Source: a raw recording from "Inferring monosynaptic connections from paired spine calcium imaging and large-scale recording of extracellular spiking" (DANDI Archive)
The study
Embryonic Wistar rat cortical neurons were grown on high-density microelectrode arrays of 26,400 electrodes. Calcium in dendrites and spines was imaged while about 1,000 electrodes recorded spiking across the network. The authors ask whether the neuron driving a given spine can be identified by matching the spine's calcium signal to the recorded spike trains.

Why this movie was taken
It is one of many paired recordings, here from culture 3112, and was not chosen for what it shows. Activity is spontaneous; no stimulus or drug is recorded. One grey panel shows the whole field, a single spinning-disk confocal plane. The calcium indicator is not named; cell bodies, dendrites and spines brighten when their calcium rises. Any faint regular grid is the chip's electrodes. The array recorded 133 sorted units at the same time, not necessarily the cells in view. Imaging ran at 9.8 frames/s; the clip is an excerpt (raw frames 592-1131 of 1800), with 3 raw frames averaged per movie frame (about 0.3 s) and pixels binned 2x2, so fast or very fine signals are blurred. It runs 0 to 54.82 s in 180 frames. Contrast is fixed (gamma 0.6); motion and bleaching are uncorrected. Scale is not recorded, and the picture may be rotated or mirrored.

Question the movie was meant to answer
Does calcium change in the cells and processes in view during spontaneous activity, and if so when and where?

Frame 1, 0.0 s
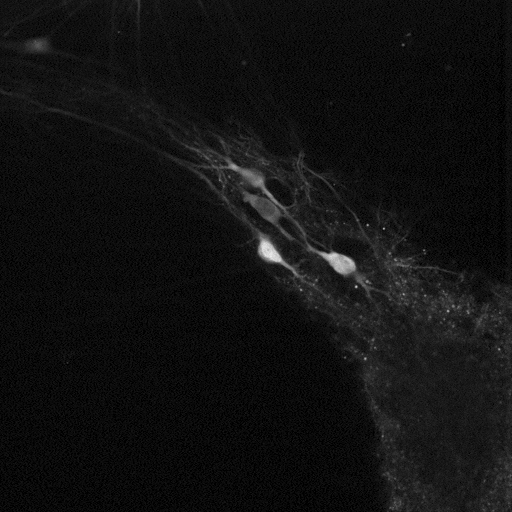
Cortical neurons here have gathered into a cable of cell bodies and neurites that widens into a dense, puncta-studded mass, probably a clump of cells and neuropil, with bare chip on either side. Four neurons lie along the cable, their spindle-shaped bodies and thick processes drawn out along its axis, as expected where neurites bundle together under tension. A fifth, blurred body sits farther along the bundle, probably out of the focal plane.

In such cultures, neurons excite and inhibit one another through synapses and often fire in network-wide bursts. Each spike opens voltage-gated calcium channels in the soma and dendrites, while glutamate can admit calcium at single spines through NMDA receptors. Pumps and exchangers then clear it, typically over a fraction of a second to seconds. The experiment asks when and where these rises occur, so that they can be matched to recorded spikes.

At this moment two neurons are much brighter than their two neighbours, and one of these bright cells shows a faint nuclear outline. That could mean higher calcium, but unequal indicator loading or expression and depth would look the same. One frame cannot separate them, so whether any cell is active remains open until its signal changes. The bright puncta could be spines, boutons or debris.

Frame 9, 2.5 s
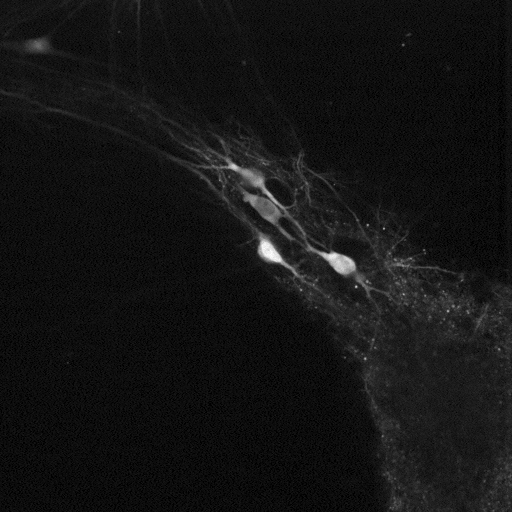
The neurons have just gone through a shared burst of activity. Between 0.6 and 0.9 s, calcium rose almost together in the cell bodies, their thick dendrites and the fine neurites all along the cable, then fell more slowly, leaving the thick processes and several somata still raised at 2.5 s. Such breadth points to a network burst, with synaptic excitation driving spikes that open calcium channels across many cells; the array recorded a peak of network firing at 0.8 s. A focus shift would be unlikely to give this rise and decay. Which cell led is lost at this time resolution.

The fine neurites peak early and dim first, probably because their large surface for their volume lets calcium enter and be cleared quickly. In one of the dimmer neurons the cytoplasm brightens around a darker nucleus. The bright neuron nearer the mass joins fully: its soma rises by about 40%, peaks one frame after the fine neurites and decays slowly. Its rise is small only as a fraction of a high starting level, so it probably carries much indicator, which also buffers calcium and slows its clearance.

A thin process, probably an axon, briefly lights up across chip I had called bare.

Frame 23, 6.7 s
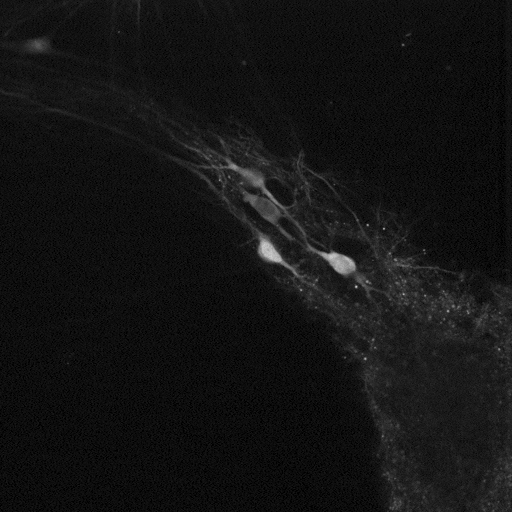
The network has fallen quiet, and the neurons are clearing the calcium left by the burst. No cell body or neurite shows a fresh rise between 2.5 and 6.7 s. Calcium signal instead declines everywhere it had risen. The dimmer neuron with the visible nucleus and the thick processes are nearly back to rest by about 4-5 s, while the upper dimmer soma and both bright somata take longer. Pumps and exchangers are probably removing calcium, with release from buffers and from the indicator itself stretching the tail. Bleaching alone is unlikely, because many puncta and the dense mass barely dim while the dendrites clearly do.

The neuron nearer the mass clears slowest: its soma loses about a quarter of its signal over this interval and has not levelled off at 6.7 s, though its branches reaching into the mass faded within 2-3 s. Much of its brightness is therefore lingering burst calcium on top of a high baseline. The fine neurites crossing the chip also fade back toward invisibility. The steady puncta gave no sign of separate synaptic calcium events here; some may be debris or indicator aggregates.

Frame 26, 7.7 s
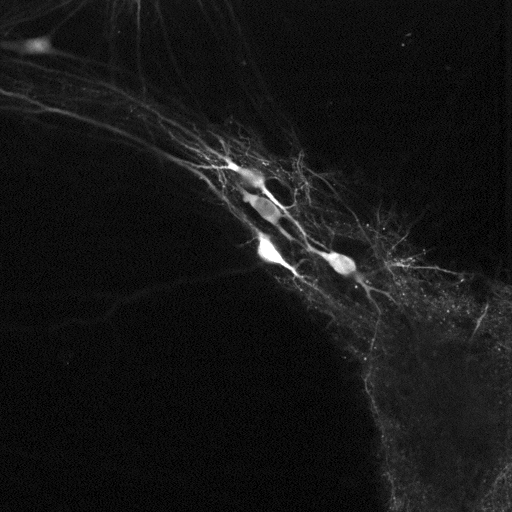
A second network burst has swept through the culture, about 6 s after the first. Between 6.7 and 7.0 s, calcium jumps in the cell bodies, their thick processes and the fine neurites along the cable, again too synchronously to tell which cell led. Recurrent excitation probably reignited once synapses and excitability had recovered from the first burst, though the frames show neither spikes nor synaptic input.

Fine neurites peak at 7.0 s and are already fading by 7.4-7.7 s, while the upper soma and the soma nearer the mass are only about two-thirds up at 7.0 s and peak one frame later, repeating the earlier difference between thin and thick compartments. The outer bright neuron reaches display saturation, so its true peak and early decay are hidden. The soma nearer the mass rises by about 60%, and its branches and a long process running along the mass's edge brighten even more strongly, so this cell takes full part.

The same thin process lights up across the chip, pointing toward the outer bright neuron; it may be that cell's axon. Several isolated puncta barely change, which argues against a focus or illumination shift.

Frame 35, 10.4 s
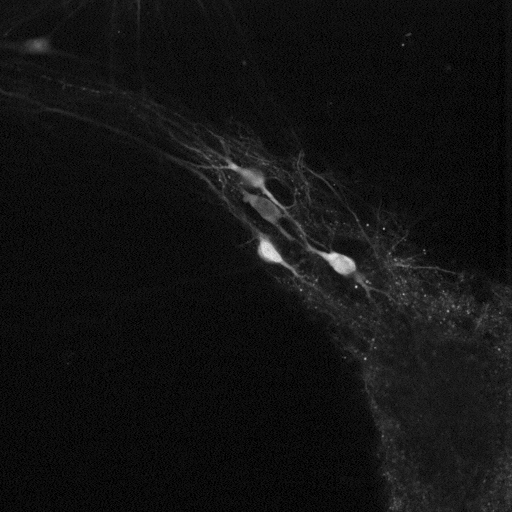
The neurons are clearing the second burst's calcium, while a few weaker signals appear on top of the decline. The outer bright neuron drops out of saturation between about 8.6 and 9.5 s, its thick process fades with it, and the suspected axon across the chip is nearly invisible by 9.5 s. In the dimmer neuron with the visible nucleus, cytoplasm and nuclear region both fall, the cytoplasm faster, as expected if calcium entered through the surface membrane and is being removed there.

Against this decline, a beaded fibre brightens by about 9.2 s and stays visible at 10.4 s. Its string of swellings can be followed from near the blurred body along the bundle to beside the upper dimmer neuron, more than half the width of the field. That length and beading suit an axon with varicosities, probably spiking and driven from a soma out of view, better than a local spiny dendrite. One neurite fanning across the chip also brightens, peaking near 9.5 s.

At about 8.9-9.2 s the fall also pauses in the soma nearer the mass and in the upper dimmer neuron with its thick process, while branches in the mass and some fine neurites rise slightly. This looks like a weak event in part of the network, far below burst size.

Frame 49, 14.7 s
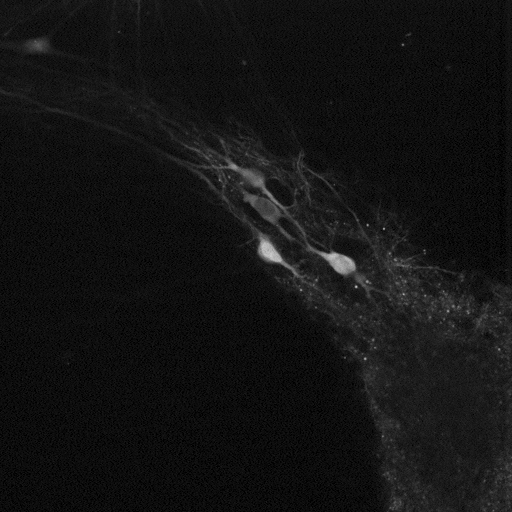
The network fires no burst here, but the blurred cell farther along the bundle becomes briefly active by itself. At 11.6 s its signal rises by about 30% within one frame and then decays over about a second. The dimmer neuron with the visible nucleus and a patch of fine neurites rise by less than a tenth at the same moment, and no other soma joins. This is probably a short run of spikes in one cell with a few connected partners. A focus shift should not pick out this cell.

The other neurons keep clearing the second burst's calcium. The dimmer neuron with the visible nucleus and the thick process leading from the upper one towards the neuron nearer the mass are close to rest by about 12-13 s. Both bright somata lose about a fifth to a quarter of their signal between 10.4 and 14.7 s; the one nearer the mass is still falling, so part of its brightness is slow calcium clearance and part probably a high indicator level.

The beaded fibre has lost its signal by about 13 s, far more slowly than burst signals in fine neurites, so its activity was a transient, perhaps with continued spiking or strong local buffering.

More than 7 s have now passed since the second burst began, longer than the roughly 6 s gap before it, so the bursts do not keep a strict clock.

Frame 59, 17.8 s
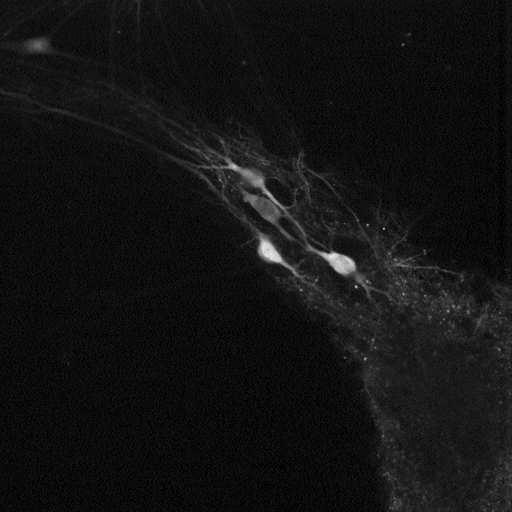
A third network burst has recruited the same cells, about 8 s after the second began. Between 14.7 and 15.3 s calcium rises in the somata, thick dendrites and fine neurites along the cable and in branches entering the mass. The frame at 15.0 s catches it partway: fine neurites have made roughly 80% of their rise, the upper soma and the soma nearer the mass less than half. Thin processes probably gain calcium faster for their volume; no one cell can be named as leader. The repeated recruitment suggests shared recurrent excitation, with the unequal gaps of about 6 and 8 s fitting variable ignition after recovery.

Fine neurites fade markedly by 16.2 s, while the outer bright neuron stays saturated until then and leaves saturation by about 16.8 s. The suspected axon lights up almost to that soma and appears to fork on the chip, strengthening the idea that it belongs to this cell. In the dimmer neuron the cytoplasm rises around a darker nucleus, then falls back toward it.

Such bursts make it hard to identify a spine's driver, because many neurons probably spike together; isolated events like the earlier beaded fibre should be more informative.

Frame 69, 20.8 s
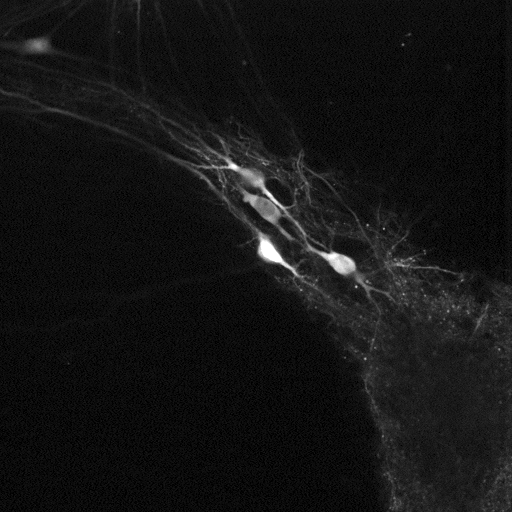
The network has fired a fourth shared burst, only about 5 s after the third began. The cells were still clearing calcium until 19.3 s; by 19.9 s the somata, thick dendrites, fine neurites and branches in the mass had all risen together. With gaps now of roughly 6, 8 and 5 s, the circuit can evidently recover enough to reignite within 5 s, so the longer waits probably reflect when chance firing tips it over.

In the upper dimmer neuron, the dendrite bases outshine the soma, probably because thin processes gain calcium faster for their volume, though the soma may also lie partly out of focus. Fine neurites fade by 20.8 s, while the outer bright neuron stays saturated and its suspected axon dims.

The process along the mass's edge now appears continuous with a branch of the neuron nearer the mass, so it probably belongs to that cell, though crossing neurites could mimic this.

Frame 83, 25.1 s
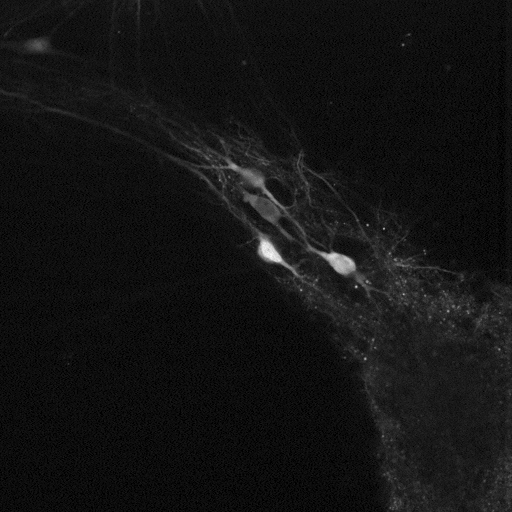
Part of the network has fired again, with the outer bright neuron the main participant in view. Between 22.7 and 23.3 s, about 3 s after the fourth burst began, its soma returns to saturation and calcium rises in its dendrites, including fine branches, and in many fine neurites along the bundle. Branches in the mass rise by about 40% and the process along the mass's edge by a sixth. The two dimmer neurons and the one nearer the mass rise by only a few per cent to about a fifth in places, and the blurred cell not at all. The array saw a matching small peak, 516 spikes against roughly 1,240-1,660 in each shared burst so far. So this is a partial network event, probably reaching spike threshold in a subset of cells while others received weak input or were inhibited. A focus shift should not spare these neighbours.

The process across the chip lights with this soma, strengthening its identification as that cell's axon. Fine processes dim by 23.6 s, while the soma stays bright and is out of saturation by 24.8 s. Such selective activity should help match calcium to individual units better than shared bursts.

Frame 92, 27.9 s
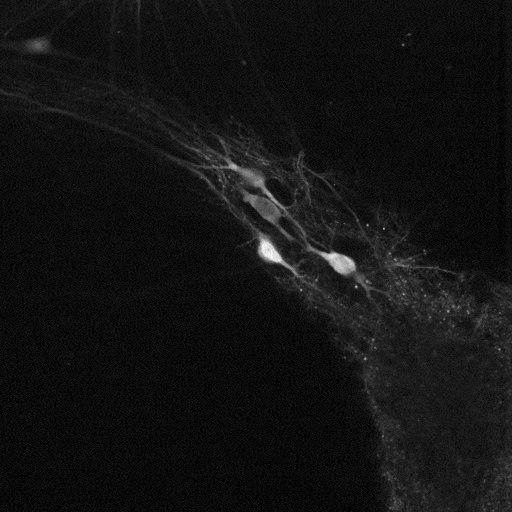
The network has fired a fifth shared burst, about 6 s after the fourth. Between 25.1 and 25.4 s, calcium rises in the fine neurites, thick dendrites, somata and branches entering the mass. The outer bright neuron joins fully only about 2.5 s after the partial event, returning to saturation with its suspected axon lit across the chip. The partial event therefore neither set off a network burst at once nor left this cell unable to join the next one; it probably recruited too few neurons to ignite or exhaust the shared circuit. This burst is smaller than the three before it, in both calcium and spikes, so the partial event may have left some fatigue.

The suspected axon and most fine neurites fade by 26.3 s, while the outer soma leaves saturation only around 27 s. In the dimmer neuron with the visible nucleus, the cytoplasm brightens around it and then falls back. The process along the mass's edge, traceable to a branch of the neuron nearer the mass, fades about as fast as other thin processes, as expected for a thin dendrite or axon of that cell.

At 27.9 s fine neurites in the bundle turn up slightly while most somata still dim. That could be synaptic input or early spiking; one frame cannot tell whether a burst follows.

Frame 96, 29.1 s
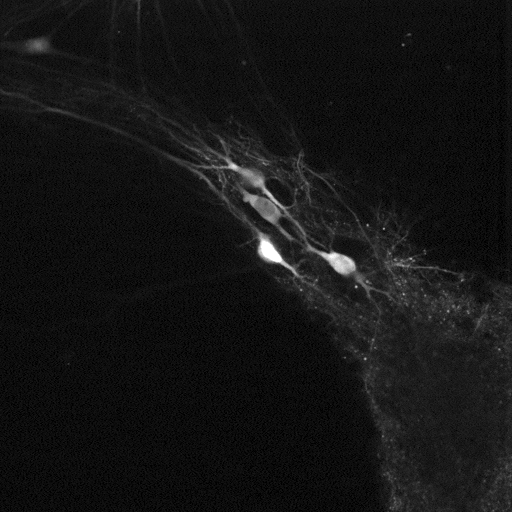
The network has fired a sixth shared burst only about 2.5-3 s after the fifth, the shortest gap so far. Between 27.9 and 28.2 s, calcium jumps in all four clear somata, their thick dendrites, the fine neurites and the branches entering the mass. The cells had not fully cleared the previous burst, so this calcium adds to what remained. The broad response suggests that excitability and transmitter supply were sufficient for another burst, weakening my idea that recovery sets the spacing. Cortical cultures elsewhere can fire bursts in clusters, and this may be a pair, perhaps helped by lingering depolarization or synaptic facilitation.

The suspected axon of the outer bright neuron lights together with its soma and clearly forks on the chip, then fades by 28.8-29.1 s. That soma stays saturated at 29.1 s, hiding its decay. In the dimmer neuron with the visible nucleus, the cytoplasm brightens around it and is already falling back.

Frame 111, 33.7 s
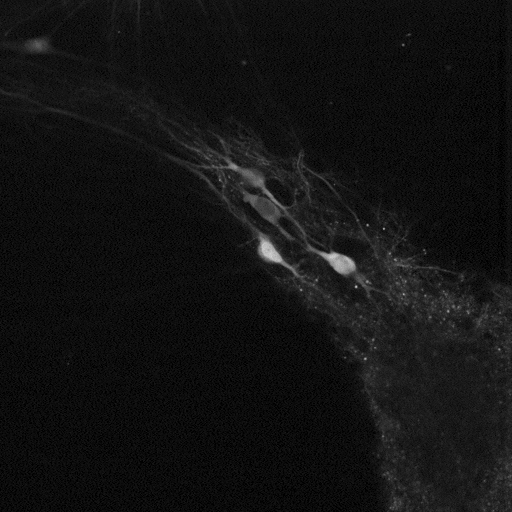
The network has gone quiet after the closely spaced fifth and sixth bursts, and the neurons are clearing the calcium both left behind. None of the four clear somata or their thick processes shows a fresh rise through 33.7 s, over 5 s after the sixth burst began; the blurred cell rises only faintly near 30.9 s. The pair therefore did not grow into a longer train, which fits two bursts followed by a pause, though one pair cannot establish a pattern.

The outer bright neuron comes out of saturation at about 29.7-30.3 s, 1.5-2 s after onset and about as fast as after the third and fifth bursts. Calcium left over from the fifth burst thus did not visibly prolong the response, perhaps because the sixth burst was itself moderate in size.

In the dimmer neuron with the visible nucleus, the cytoplasm falls faster than the nuclear region until about 30 s, restoring the resting contrast, and both then settle together by about 32 s. The process along the mass's edge also fades into the background, so its signal was a transient, not a steady label. The soma nearer the mass is again the slowest to clear and is still falling at 33.7 s.

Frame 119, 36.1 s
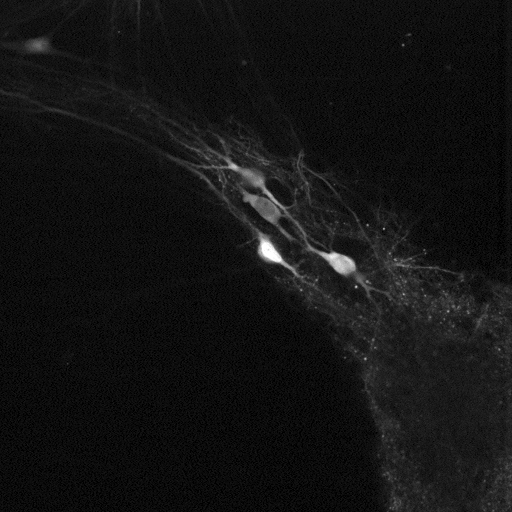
The network has fired a seventh shared burst, about 6 s after the sixth began, so a single burst has followed the close pair after a gap like several earlier ones.

The frames catch this rise especially early. By 34.0 s the fine neurites have made about half of their rise, while the upper soma and the soma nearer the mass have made about a quarter and climb further by 34.3 s. That fits calcium building faster in thin processes, though continued spiking through the burst could also lift the somata later. In the outer bright neuron, calcium rises first in the cytoplasm around a darker nucleus, before saturation hides the boundary at 34.3 s. This is expected if calcium enters at the surface and reaches the nucleus more slowly, although a nucleus holding less indicator would look similar.

The suspected axon lights with this rise and fades by about 35.2 s, while the outer soma begins to leave saturation only by 36.1 s. The soma nearer the mass rises by about half and decays slowly, and its branches brighten even more strongly.

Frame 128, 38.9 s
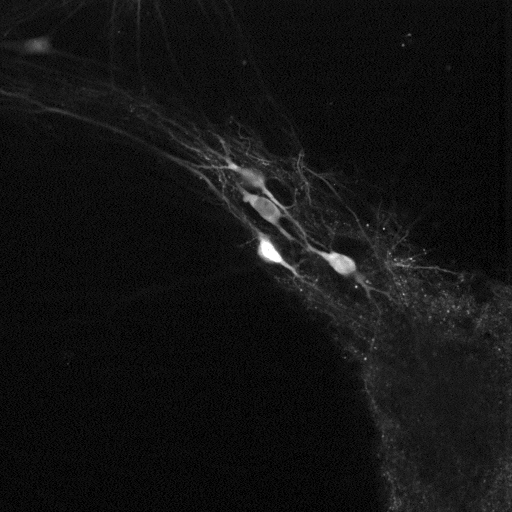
The network has fired an eighth shared burst, only about 4 s after the seventh. The neurons were still clearing calcium until 37.4 s. By 38.0 s the four clear neurons' thick dendrites, the fine neurites and the branches entering the mass had all brightened, and the outer bright neuron was back at saturation. Gaps now run from roughly 3 to 8 s with this one in between, so my "pair followed by a pause" looks less like a distinct mode and more like one end of a variable ignition time, though eight bursts are few.

Recruitment is weaker this time. The blurred cell gains only about half of its resting signal, where it often doubles or trebles, and a short process within the mass responds at about a quarter of its usual size. The array agrees, with 958 spikes, the fewest in any shared burst so far. Incomplete recovery after a short gap could explain this.

The neurites that fan across the chip towards a point beyond the field brighten with this burst, as with earlier ones, so cells out of view probably take part.

Fine neurites fade markedly by 38.6 s, and the outer neuron's suspected axon dims. In the dimmer neuron with the visible nucleus, the bright cytoplasmic rim is already falling back.

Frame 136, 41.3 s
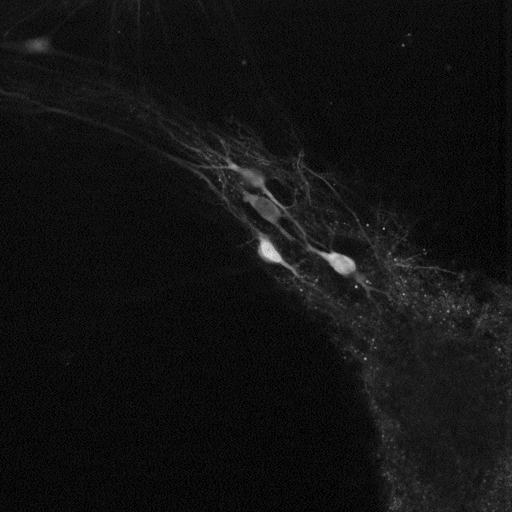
The network has gone quiet again, and the neurons are clearing the eighth burst's calcium; no shared rise appears through 41.3 s. The outer bright neuron is largely out of saturation by about 39.5-39.8 s, a little sooner after onset than in the larger seventh burst, as expected if this weaker burst drove fewer spikes in it. From there its soma, dendrite and fine branches decline smoothly, with no sign of extra spikes.

In the dimmer neuron with the visible nucleus, cytoplasm and nuclear region fall together after about 39.5 s, with the nuclear region staying about a third dimmer, so the visible nucleus at rest probably reflects less indicator there rather than a calcium difference. The neurites fanning across the chip have faded by 41.3 s, so their brightness after the burst was a calcium transient rather than steady label. The soma nearer the mass loses about a sixth of its signal, more slowly than the others, and the isolated puncta persist, which argues against focus drift or bleaching as the main cause.

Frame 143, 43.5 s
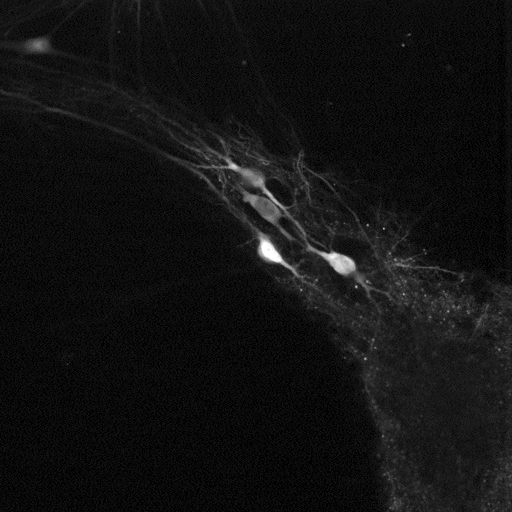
The network has fired a ninth shared burst, about 4 s after the eighth, repeating that shorter gap. Calcium rises between 41.3 and 41.7 s in the somata, dendrites and fine neurites along the cable, and the blurred cell farther along brightens too, so it also appears to take part.

The rise is again staged. Fine neurites are already bright at 41.7 s, while the outer bright neuron still shows its nucleus and saturates only by 42.0 s, as thick dendrites and the other somata climb further. This repeats the seventh burst's order and supports faster calcium build-up in thin processes, with continued spiking still possible.

The outer neuron's forked axon is mostly gone by 42.9 s, but its soma begins to leave saturation only around 43.2-43.5 s. A short, straight process within the mass also brightens and then fades, so this part of the mass holds responsive neurites, not only steady puncta.

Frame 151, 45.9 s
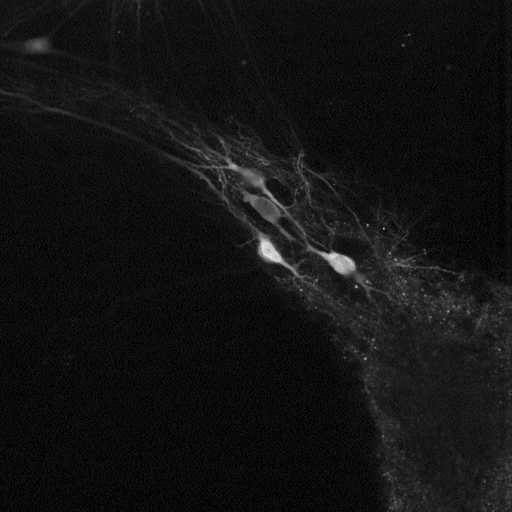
The neurons spend most of this interval clearing the ninth burst's calcium, and a new event may be starting at its end. The outer bright neuron comes out of saturation by about 44.4 s, and its soma keeps dimming to about 45.6 s. The dimmer neurons, the thick processes and the process along the mass's edge fade as well. The neuron nearer the mass again clears slowest.

At 45.9 s the fine neurites in the bundle have brightened by a third or more over 45.6 s, with smaller rises beside the mass. The outer bright neuron has turned up too, by about 7% in its soma and a quarter in its thick dendrite, and the neuron with the visible nucleus rises slightly. The upper soma and the one nearer the mass have only stopped falling. A focus shift is unlikely, because cells in the same plane respond so differently. In several earlier bursts fine neurites also brightened first, so this could be the leading edge of a tenth, about 4 s after the ninth. It could equally be a partial event like the one led by this outer neuron near 23 s; one frame cannot tell.

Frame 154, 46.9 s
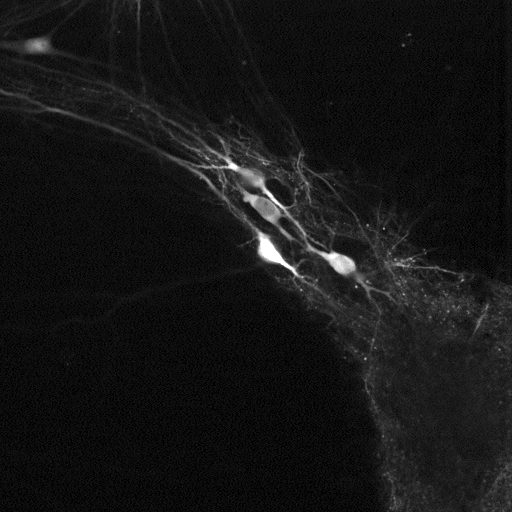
The network has fired a tenth shared burst, confirming that the faint brightening of fine neurites at 45.9 s was its leading edge. By 46.2 s calcium has risen in the somata, thick dendrites, fine neurites, branches entering the mass and the blurred cell farther along the bundle. As in most earlier bursts, fine neurites complete their rise before the slower somata, and the outer neuron is the first soma to turn upward. Faster calcium build-up in thin processes would explain the fine neurites, but early synaptic input or axonal spiking could contribute.

The last three gaps are all close to 4 s, steadier than the earlier 3 to 8 s. Recovery may now be setting the pace more than chance firing, though three gaps are few.

Fine neurites and the outer bright neuron's forked axon dim between 46.2 and 46.9 s, while its soma stays saturated. The upper dimmer neuron's thick dendrites also stay bright at 46.9 s, whereas its neighbour's cytoplasmic rim is already falling back towards the nuclear level.

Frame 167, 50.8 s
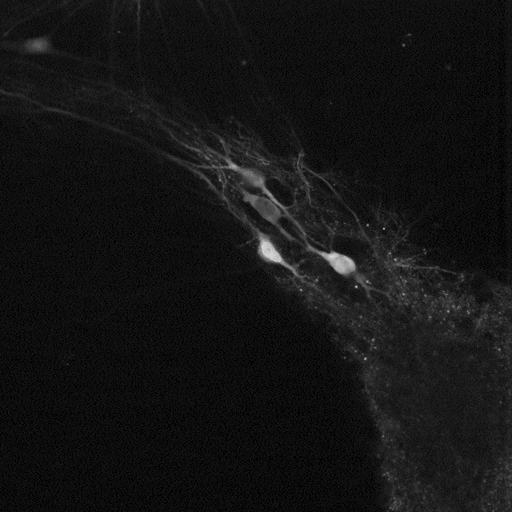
The network stays quiet for most of this interval after the tenth burst, and the neurons clear the calcium it left. Almost 5 s have passed since onset, so the three gaps near 4 s did not mark a fixed rhythm. This weakens my idea that recovery had taken over the pacing, and a variable ignition time fits better.

At 50.8 s activity turns up again. Fine neurites in the bundle brighten by about a fifth over 50.5 s, and the outer bright neuron's thick dendrite by a tenth, while the upper soma and the one nearer the mass do not rise. This resembles the start of the previous burst, though it could remain a partial event.

The outer bright neuron comes out of saturation between about 48.1 and 49.0 s, as slowly as after other large bursts, while its forked axon is nearly gone by 48.1 s. The upper dimmer neuron's dendrite bases fade fastest up to about 49 s and then level off. Its neighbour's cytoplasm returns to its resting contrast with the nucleus, staying brighter than the nuclear region.

The short process within the mass and the one along its edge fade too, yet most puncta there keep their brightness to within several per cent, so they probably hold steady label rather than calcium signal.

